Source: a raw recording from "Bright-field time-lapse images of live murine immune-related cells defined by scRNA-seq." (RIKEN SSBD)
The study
The depositors filmed single live mouse cells without labels, then isolated each with an automated cell picker and profiled it by single-cell RNA sequencing, which gave its type. One set covers three cell lines (T cell, leukemia, hematopoietic progenitor), the other primary blood mononuclear cells (CD4+ T, CD8+ T and B cells).

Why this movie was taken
It is one of many recordings in a collection pairing live-cell images with a sequencing-defined type, and was not chosen for a particular event. The cell was assigned to the leukemia line; that the lines were imaged as a mixture is inferred from the file name. Greyscale bright field, Nikon Ti2-E, 20x objective, one focal plane. Brightness is optical contrast and depends on focus; there is no reporter. 30 frames, 1 min apart, 0 to 29 min. The field is a 32 x 32 µm crop, enlarged 4x to 0.08 µm per pixel, so the enlargement adds no real detail. Contrast is fixed; no frames were dropped or averaged. The crop appears to be re-centred on the cell in each frame (inferred), so travel across the dish cannot be read. No treatment, stimulus or control is recorded; medium, temperature and substrate are unknown.

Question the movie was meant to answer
What do the outline, size and internal texture of a cell of this type look like in bright field, and do they change over 29 min?

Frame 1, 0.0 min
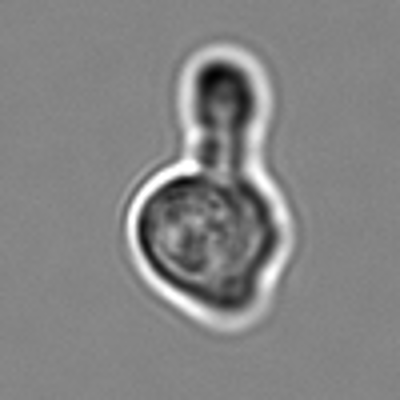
This is a single live mouse leukemia cell, typed afterwards by its RNA, so everything here must be read from its unlabelled shape and refractive texture. In leukocytes generally, an actomyosin cortex under the membrane sets cell shape: even tension keeps the cell round, while local actin assembly pushes out pseudopods, local cortical weakness lets pressure inflate blebs, and rear contraction gathers a uropod. The nucleus usually fills much of a blast-like cell, leaving a thin rim of cytoplasm. The recording asks whether outline, size and texture hold steady over half an hour, with no stimulus recorded.

At the start the cell is strongly polarised rather than round. Its body, roughly 11 µm across, extends a stalk about 9 µm long that narrows near the body and ends in a rounded knob, and the opposite side tapers to a blunt corner. Continuous cytoplasm appears to run through the stalk. A curved pale boundary inside the body may mark a large nucleus, but it lies only about 1.5 µm inside the edge and runs parallel to it, so an optical fringe of the rim would look the same. The sharp, unbroken edge suggests an intact cell. The knob could be a uropod, a pseudopod or a stalked bleb; one frame cannot decide, and re-centring hides any direction of travel.

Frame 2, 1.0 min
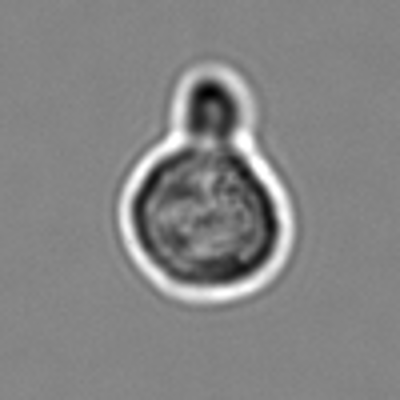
The cell rounds up its body while less of its stalk stays in view. In one minute the sharply seen part of the stalk shortens from about 9 to 5 µm and its knob narrows, while the tapered corner opposite disappears into a smooth, nearly circular body still about 11 µm across. The loss of the corner suggests that cortical tension is winning over protrusion there, probably through myosin II contraction as actin support is dismantled.

The stalk is harder to read. Its cytoplasm may be draining back into the body, but it may equally be tilting out of the focal plane, and a barely detectable trace seems to run 2–3 µm beyond the knob, as an out-of-focus continuation would. Shortening by retraction is therefore not established, and a bleb, a uropod and a long thin protrusion all remain possible. A constriction still marks the junction with the body. The internal mottling has rearranged, and a dense crescent now lies opposite the stalk, perhaps cytoplasm gathered beside a shifted nucleus; a small focus change could contribute.

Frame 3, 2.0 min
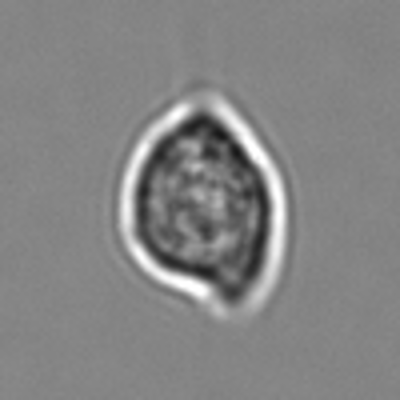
The cell swings its stalk out of the focal plane rather than clearly absorbing it, and protrudes at the other pole. The knob and narrow neck are gone from sharp view, and the body now ends there in a broad, pointed apex, but a faint straight strip continues from the apex for several micrometres in the stalk's direction. Some cytoplasm may have flowed back through a widening neck, yet an extension still seems to be attached, lying above or below the plane.

At the opposite pole, where the blunt corner stood at 0 min and near the dense crescent of 1 min, the cell pushes out a tapered protrusion about 2–3 µm long, with an indented flank on one side. The cell is therefore about 15–16 µm long and slightly under 11 µm wide. The rounding at 1 min now looks like a passing shape between protrusions rather than a lasting rise in tension over the whole cell. Contraction at one pole may be driving cytoplasm toward the other, or new actin assembly may be pushing locally. The softer edge at both tips suggests thinner cytoplasm there or a tip leaving focus. The mottling has rearranged again, and the nuclear boundary cannot be followed.

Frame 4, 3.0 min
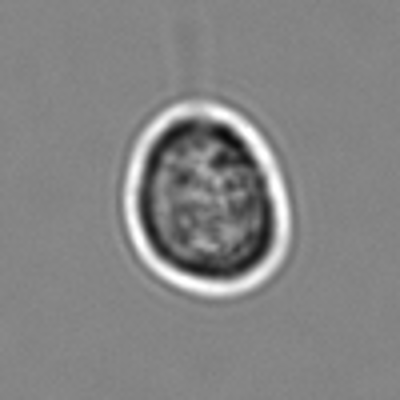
The cell has withdrawn the short protrusion it made at the pole opposite the old stalk, and its indented flank has filled out into an even curve. The body is now a smooth egg, about 13 µm long instead of 15–16 and still nearly 11 µm wide. A protrusion that appears and vanishes within two minutes was probably never stabilised by adhesion or sustained actin assembly, so cortical tension pulled it back in. A small bleb resealed by new cortex remains possible.

The egg's narrower end still points toward the stalk, so polarity persists. Beyond it the faint strip is now clearer, running at least 7 µm to the crop edge, and the cell's bright rim dims where the two meet. The extension seen at 0 min has therefore probably not been taken back: even in projection it reaches about as far, and any tilt would make its true length greater. It may be the stalk drawn out thinner, or a membrane tether, out of focus. The mottling has shifted again, with dense patches on one flank near the apex, perhaps organelles beside the nucleus.

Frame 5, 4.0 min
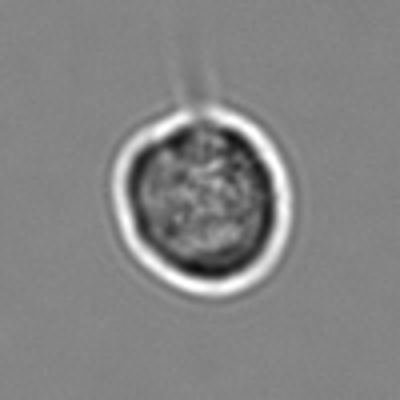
The cell still has its stalk, which now visibly joins the body: the rim is interrupted at the apex, and a strip about 2–3 µm wide leads away from the gap, clearest at the junction and fading with distance. That fading suggests an extension slanting out of the focal plane. A uropod or a long, thin protrusion now seems likelier than a transient bleb, though only motion relative to the dish could show which end leads.

The body meanwhile rounds up, widening from nearly 11 to about 11.5 µm while shortening slightly. One flank bulges into a broad shoulder, with a shallow crease between it and the apex, so cytoplasm is probably shifting sideways where the cortex yields, while the cortex beside the stalk stays constricted. The dense crescent opposite the stalk is again distinct, but the nuclear boundary remains unclear.

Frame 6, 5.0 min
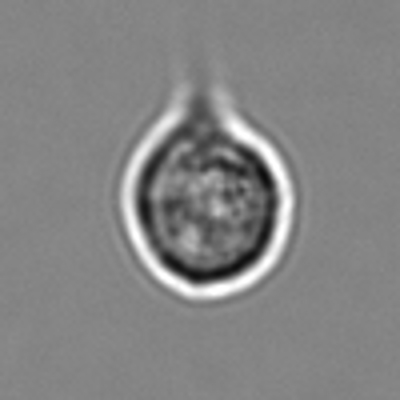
The cell now funnels its body smoothly into the stalk and becomes a teardrop. The broad shoulder and crease of 4 min are gone. The body has narrowed from about 11.5 to about 11 µm, while its apex draws out by 1–2 µm into a neck roughly 2 µm wide. Cytoplasm is probably being squeezed toward the stalk as the flanks contract, or the stalk is under tension and pulls the cortex out with it. The stalk base tilting into the focal plane could produce part of this. Either way, the dense interior runs unbroken into the neck, which supports a real cytoplasmic extension.

The shoulder therefore lasted only a minute or so, which suits a brief local yielding of the cortex. Inside, pale arcs now follow the cortex along one flank and close below the neck, perhaps outlining a large, rounded nucleus that stays in the body while only cytoplasm enters the stalk. Granules have shifted again, and the opposite pole shows just a slight corner, with no new protrusion.

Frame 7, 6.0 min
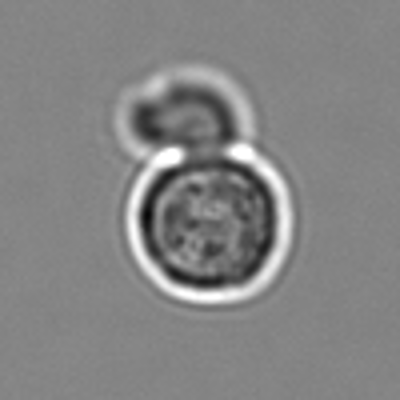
The cell gathers its long, thin extension into a broad lobe while the body rounds up. In one minute the drawn-out apex flattens and the body becomes nearly circular, just under 11 µm across. Beyond it now sits a cap about 8 µm wide and 5 µm tall, notched into two unequal lobes. The rim opens for about 3–4 µm where they meet, suggesting a continuous cytoplasmic bridge. Cortical contraction has probably squeezed cytoplasm through this neck into a region of weaker cortex. Alternatively, a tilted stalk has shortened and folded back over the body.

The cap's smooth interior suits organelle-poor cytoplasm, as in a bleb or actin-rich pseudopod, although its softer focus could hide granules. So rapid a change makes a stable uropod, which I favoured at 4 min, less convincing. The pale arc inside the body is now almost a full circle, consistent with a nucleus held back at the neck, although an optical fringe beneath the rim could mimic it.

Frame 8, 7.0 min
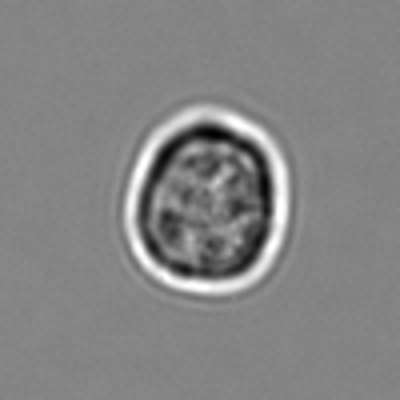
The cell has apparently taken its lobed cap back into the body and closed the constriction between them. Within a minute the 8 × 5 µm cap and its neck are gone. The rim is continuous again, and the body has lengthened toward the former cap to about 12.5 µm while staying about 10.5 µm wide. Its larger outline suggests that cytoplasm returned rather than the lobe being shed. Probably new cortex and myosin contraction drew the cap in, as in bleb retraction in other cells, while the neck relaxed. The body could instead have flowed into the cap, since re-centring hides which part moved.

Unlike at 2–4 min, no trace continues beyond the apex, so a tilted stalk is less likely here, though not excluded. A blunt apex and thicker dark band mark the old neck, perhaps gathered cytoplasm. The pale inner arc now follows the longer outline, weakening its reading as a rigid, round nucleus and favouring an edge fringe or a deformable nucleus.

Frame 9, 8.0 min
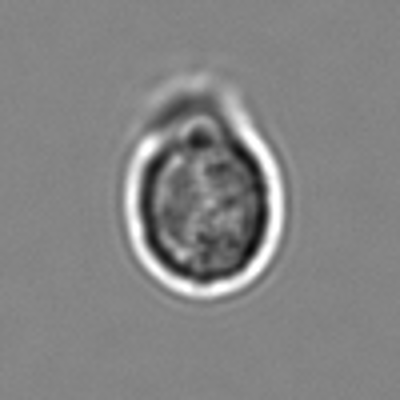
The cell pushes out a new cap at the same pole where it took one in a minute ago. The cap is about 7 µm wide and stands about 4 µm beyond the body's shoulder, so the whole cell is now nearly 16 µm long, while the body narrows only slightly to just over 10 µm. Repeated extension here suggests a persistently weak cortex or a lasting site of actin assembly.

The cap's smooth, granule-free interior and faint edge suit a bleb or a thin actin-rich pseudopod, though an extension rising out of focus would look similar. At its base, a pale arc about 3 µm wide curves over a new dense spot. It may be cytoplasm and an organelle entering the cap, or old cortex left beneath detached membrane, as in blebs of other cells. One flank runs smoothly into the cap while the other rim ends abruptly, so the opening is broad and lopsided, unlike the narrow neck at 6 min. The opposite pole stays rounded.

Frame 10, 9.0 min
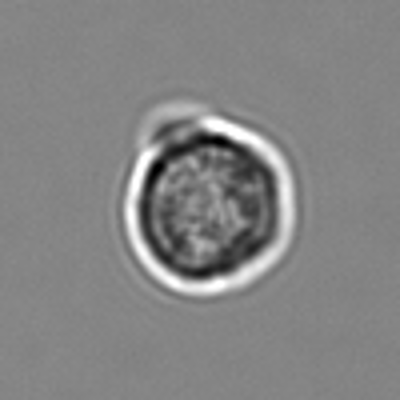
The cell is drawing its cap back in and rounding up, much as it did between 6 and 7 min, but this time a remnant is left. The cap shrinks from about 7 × 4 µm to a thin, smooth lobe about 5 µm wide and 2 µm tall, while the body widens from just over 10 to about 11 µm and becomes nearly circular. Cytoplasm has probably flowed back under contraction of new cortex, as in bleb retraction in other cells, although a cap tilting out of focus would also look smaller.

A dense band now runs unbroken beneath the lobe, where the base was open a minute ago, so the body's boundary may be re-forming there. The dense spot and pale arc are gone, so they were transient or left focus. The lobe sits to one side of the old apex, meaning the weak site shifted or the cell turned. Across the body, a flattened flank beside a blunt corner suggests uneven cortical tension; the mottling is more evenly spread.

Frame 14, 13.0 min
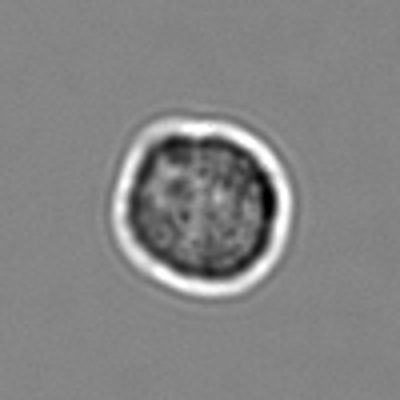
The cell makes one more protrusion at its active pole, then retracts it and stays compact for the longest spell so far. By 10 min the thin lobe has grown into a cone about 5 µm long, and its dense interior runs through a reopened base into the body. The boundary I thought was re-forming at 9 min therefore did not hold. By 11 min the cone is gone and the rim is closed, and the body is nearly 12 µm across at 11–13 min, up from about 11, which fits cytoplasm returning rather than being shed.

Cortical contraction, probably with new actin sealing the weak site, now appears to balance internal pressure. The cortex is still not uniform: blunt corners shift each minute, and a shallow notch now sits beside a low shoulder. These may be small local contractions or protrusions too weak to extend. A protrusion pointing along the optical axis could be missed. The mottling looks smoother at 12 min and granular again at 13, perhaps partly through focus.

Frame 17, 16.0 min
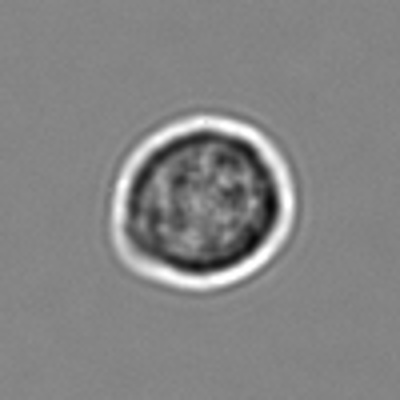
The cell's quiet spell ends with a small protrusion that lasts about a minute, after which it stays compact. At 14 min the rim opens for roughly 3–4 µm where the low shoulder stood at 13 min, and a very faint film with a wispy tip reaches about 2–3 µm beyond the body. The shoulder therefore probably marked a yielding cortex or early actin assembly. The film's low contrast suggests thin, organelle-poor cytoplasm, or a process mostly out of focus. By 15 min the rim has closed, consistent with retraction, though tilting could also hide the process.

Cortical tension remains uneven: one flank is flattened beside a pointed corner at 15 min, but refills by 16 min as a low, dimmer-edged shoulder swells on the opposite side. Between these two frames the interior pattern is largely retained and shifts by only about 10°, so the cell has not turned enough in the plane to bring the flattened side round. The shoulder is therefore a new yielding site, and weak sites are probably arising around the cortex, making my "persistent weak site" too strong. The body returns to about 11.5–12 µm, with no clear lasting change in size. No nuclear edge is resolved.

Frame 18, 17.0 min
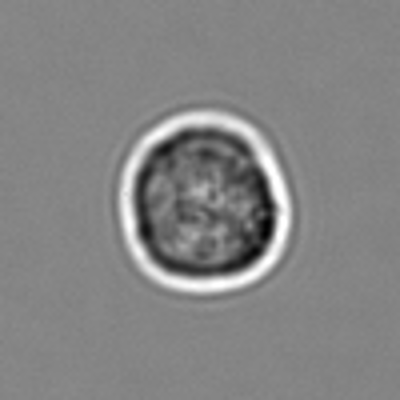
The cell takes back the low shoulder that was swelling at 16 min, and that flank is now an even curve with a uniform edge. The bulge never became a protrusion, so the cortex probably regained tension there within a minute, by local contraction or fresh actin beneath the membrane. On the opposite side, a flank has straightened and ends in a blunt corner, so tension is still uneven around the cell. The corner may be an early protrusion or simply the edge of a more contracted patch.

The thick, dense part of the margin stays on the same side in both frames, now beside the corner with a few small granules. That argues weakly against a large turn of the cell as the reason the shoulder vanished, though an optical asymmetry could also stay put. The body remains about 11–12 µm across, consistent with redistributed cytoplasm rather than a volume change. The finer mottling has rearranged, and no nuclear edge is resolved.

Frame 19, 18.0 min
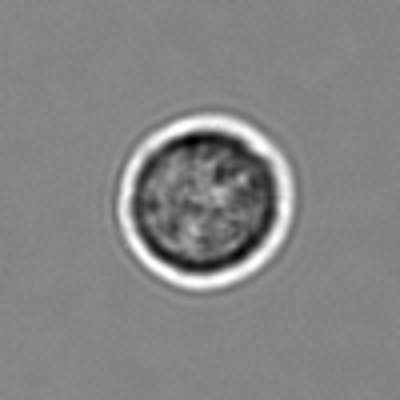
The cell rounds up again, but its cortex stays pinched at one point. The blunt corner of 17 min is gone and the straightened flank beside it has swollen outward, making the body nearly circular at about 11–11.5 µm. Cytoplasm has probably spread into the flank as contraction there eased, so the corner now looks more like the edge of a contracted patch than an early protrusion.

The refilling is uneven: a shallow notch, well under 1 µm deep, remains along that flank beside a low shoulder. A narrow band of cortex may still be contracting, or the shoulder may be a weak bulge beginning beside it. A similar notch and shoulder at 13 min preceded a brief protrusion, but here the rim is unbroken.

The dense margin beside the old corner has thinned, while the pole near the notch has darkened, which weakens my 17 min argument against the cell turning. Dark granules now lie inward of the notch, and no nuclear edge is resolved.

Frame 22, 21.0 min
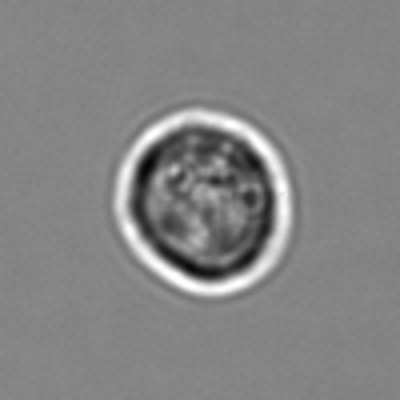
The cell keeps changing shape without sending out a distinct protrusion. By 19 min the notch has filled and the body has stretched into a lemon about 13 µm long and 11 µm wide, tapering to a blunt corner beside a straight flank. The notch and shoulder therefore did not lead to a protrusion as at 13 min. By 20 min the cell is nearly round again, about 11.5 µm across, and by 21 min it has lengthened to about 12.5 µm along an axis roughly perpendicular to the first. Cortical contraction is probably shifting from flank to flank, squeezing cytoplasm along whichever axis yields. The interior pattern keeps its orientation from 20 to 21 min, so this last lengthening is a real change of shape rather than a turn in the plane; tumbling earlier in the interval is not excluded.

Inside, granules gather in one half at 20–21 min, leaving the other smoother, perhaps organelles displaced by an off-centre nucleus. A dark, round granule with a pale surround stands out at 21 min near the margin. Its dark centre and pale ring repeat the contrast of the whole cell, which hints at something denser than the cytoplasm, such as a lipid droplet, known for its high refractive index (PMC6027917), or a lysosome, rather than a watery vesicle; its depth relative to focus leaves this open. On the granular side, the dense margin thins at the newly extended pole, where cortex may be yielding, though the rim stays closed.

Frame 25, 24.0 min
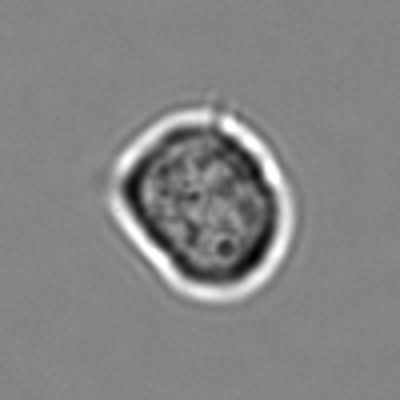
The cell starts protruding again, now with thin processes rather than a broad cap. By 22 min it has extended a beaded projection about 5 µm long and under 2 µm wide, interrupting the rim to one side of the pole where the margin had thinned. By 23 min it is gone and the rim has closed. Its narrowness suggests actin-driven extension or a membrane tether more than a pressure-filled bleb, though withdrawal and tilting out of focus remain hard to separate.

A nearby flank then straightens, and by 24 min the body comes to a sharp corner. The rim is now broken at two separate places: a small gap carrying a faint wisp 1–2 µm long, and the tip of the corner itself, where a second, even fainter trace leaves the cell. The corner may therefore be cortex drawn out by a thin process under tension, with contraction of the flank beside it helping, so two processes seem to be beginning or passing out of focus at once.

The dark granule persists throughout, drifting more than 4 µm along the margin, about 1.5 µm each minute. Either the cytoplasm carries it or the cell turns, which could also bring the old process site to the wisp's gap. The corner does not move with it, so simple rigid turning is not enough.

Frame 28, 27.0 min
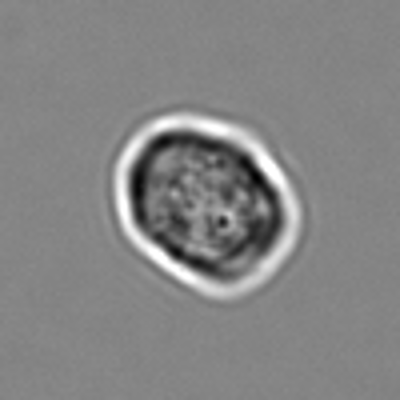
The cell withdraws its faint processes and stays compact, then begins to swell at a different pole. By 25 min both rim gaps have closed and the sharp corner has softened, so neither the wisp nor the trace at the corner developed into a longer process, unless they tilted out of focus. The corner's relaxation once its rim gap closed fits a process that had been pulling on it. The cell is rounder at 26 min, with a new corner forming. By 27 min that corner is a broad, dimmer-edged pole between two straightened flanks, whose contraction is probably squeezing cytoplasm toward it.

Inside this pole, a dark arc now lies about 1–1.5 µm beneath the rim, with smooth cytoplasm between them. This resembles the cap base at 8 min and could be membrane lifting off old cortex, an actin-rich zone excluding organelles, or a fold at another depth.

The dark granule moves about 3 µm inward by 26 min, when it looks smallest and sharpest, then shifts partly back. In-plane turning alone would not carry it inward, so cytoplasmic flow, transport or rolling is likelier.

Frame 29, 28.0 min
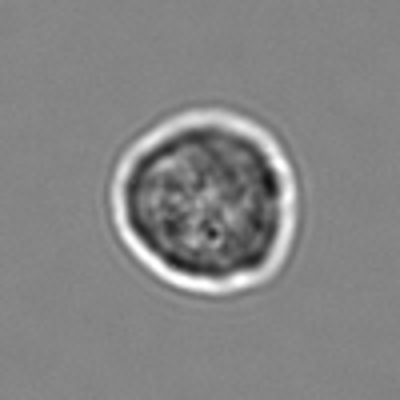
The cell pulls back the broad pole it was swelling at 27 min and becomes rounder: its long axis shortens while the contracted flank beside that pole bulges outward, leaving a body roughly 12 µm across. Cytoplasm has probably flowed back as cortical tension recovered at the pole and eased along the flank. On the other side of the cell, a different flank has flattened, so contraction still seems to be moving around the cortex.

The return is incomplete. A low, dimmer-edged shoulder remains between a shallow notch and a small kink with a dense patch of margin, perhaps two contracted spots bracketing a softer stretch of cortex. The dark arc beneath the rim is reduced to a faint fragment, so the resemblance to a cap base at 27 min did not lead to a cap; an actin-rich zone being taken apart or a shift in focus could explain its fading.

The dark granule persists and moves only about 1 µm, which argues weakly against a large roll of the cell.

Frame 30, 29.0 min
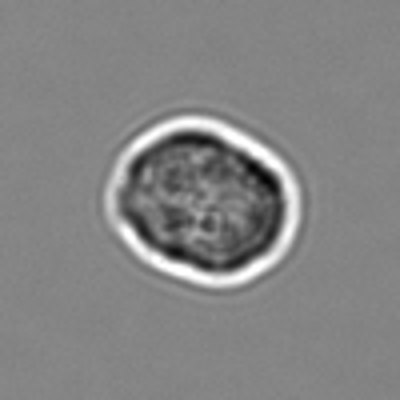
The cell lengthens again, to about 13 µm by just under 11 µm, as two roughly opposite flanks straighten and their margins thicken. Contraction there is probably squeezing cytoplasm toward the poles between them. The soft shoulder of 28 min has gained an even, sharp edge, so its cortex has probably firmed up. At the opposite pole, the rim dims and the dense margin thins over a stretch 2–3 µm wide, perhaps a newly yielding cortex or an early protrusion, but nothing yet extends beyond it.

The dark granule looks broader and less sharp but has moved under 1 µm, and the interior pattern keeps its orientation, so turning or a large roll is unlikely to explain the new shape, although focus has probably shifted slightly.

Over 29 min, the body stays about 11–13 µm across, while its outline is remodelled within minutes, without a lasting change in apparent size. The early large extensions give way to rarer, thinner ones, and the nuclear edge is never securely resolved.

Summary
A leukocyte's shape reflects a balance between actomyosin tension in its cortex, internal pressure and local actin assembly. Here that balance kept shifting. At 0 min the cell carried a stalk about 9 µm long with a knob. By 2 min the stalk had left sharp view, but a faint strip at 2–5 min, reaching at least 7 µm beyond the body at 3 min, shows that an extension was probably still attached and slanting out of focus rather than absorbed. At 6 min a broad, lobed cap stood at this pole. It was gone at 7 min, back at 8, reduced at 9, cone-shaped at 10 and gone at 11, as if one stretch of cortex repeatedly yielded and recovered. The cell then stayed mostly compact, with brief, thin protrusions at 14, 22 and 24 min, the last at two places at once. Between these, flattened flanks, corners and shoulders came and went within minutes, probably as contraction moved around the cortex and displaced cytoplasm. At 29 min the cell was closed and oval. Myosin, actin and pressure are inferred, not seen.

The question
The movie answers this partly. This cell has a body about 11–13 µm across, a sharp margin and a mottled, granular interior. Its outline clearly changes, from stalked (0 min) to teardrop (5 min), capped (6, 8 and 9 min), nearly round (18 and 20 min) and oval (29 min). Body size shows no clear lasting change, but one focal plane gives no volume. Texture often rearranges beyond recognition within a minute, although some neighbouring frames (15–16, 20–21 and 28–29 min) still match with little rotation, so those shape changes are not simple turning. Focus contributes, and no nuclear edge is securely resolved; the pale arcs at 5–7 min keep nearly the same distance from the rim whatever the cell's shape, which favours an optical fringe. One cell cannot define what is typical of the leukemia line or separate it from the other types; another cell of this line, filmed the same way, stayed compact throughout.

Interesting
1. Protrusions become rarer and thinner after about 10 min. The cell may be settling after handling, losing adhesion or responding to illumination. I am fairly sure of the trend in this focal plane, but not of its cause. Longer recordings in 3D, with varied light dose and time since plating, would test it.

2. The cap at 6–10 min returns at roughly the same pole, which may mean a cortical weak site or a lasting polarity cue. I am moderately confident that it recurs, but unsure whether it is a bleb or an actin-rich pseudopod. Blebs in other cells expand in 10–30 s and retract over 1–2 min (PMC4632591), so one frame a minute can miss a whole growth phase. Imaging F-actin, myosin II and membrane every few seconds, with myosin or Arp2/3 inhibitors, would separate these.

3. A dark, round granule can be followed from 21 to 29 min, moving along the margin and then inward by 1–2 µm a minute. It could report cytoplasmic flow, transport or rolling. I am moderately sure it is one object, but unsure whether it is a lipid droplet, a lysosome or another vesicle. Lysosome or lipid dyes with z-stacks and microtubule disruption would help.

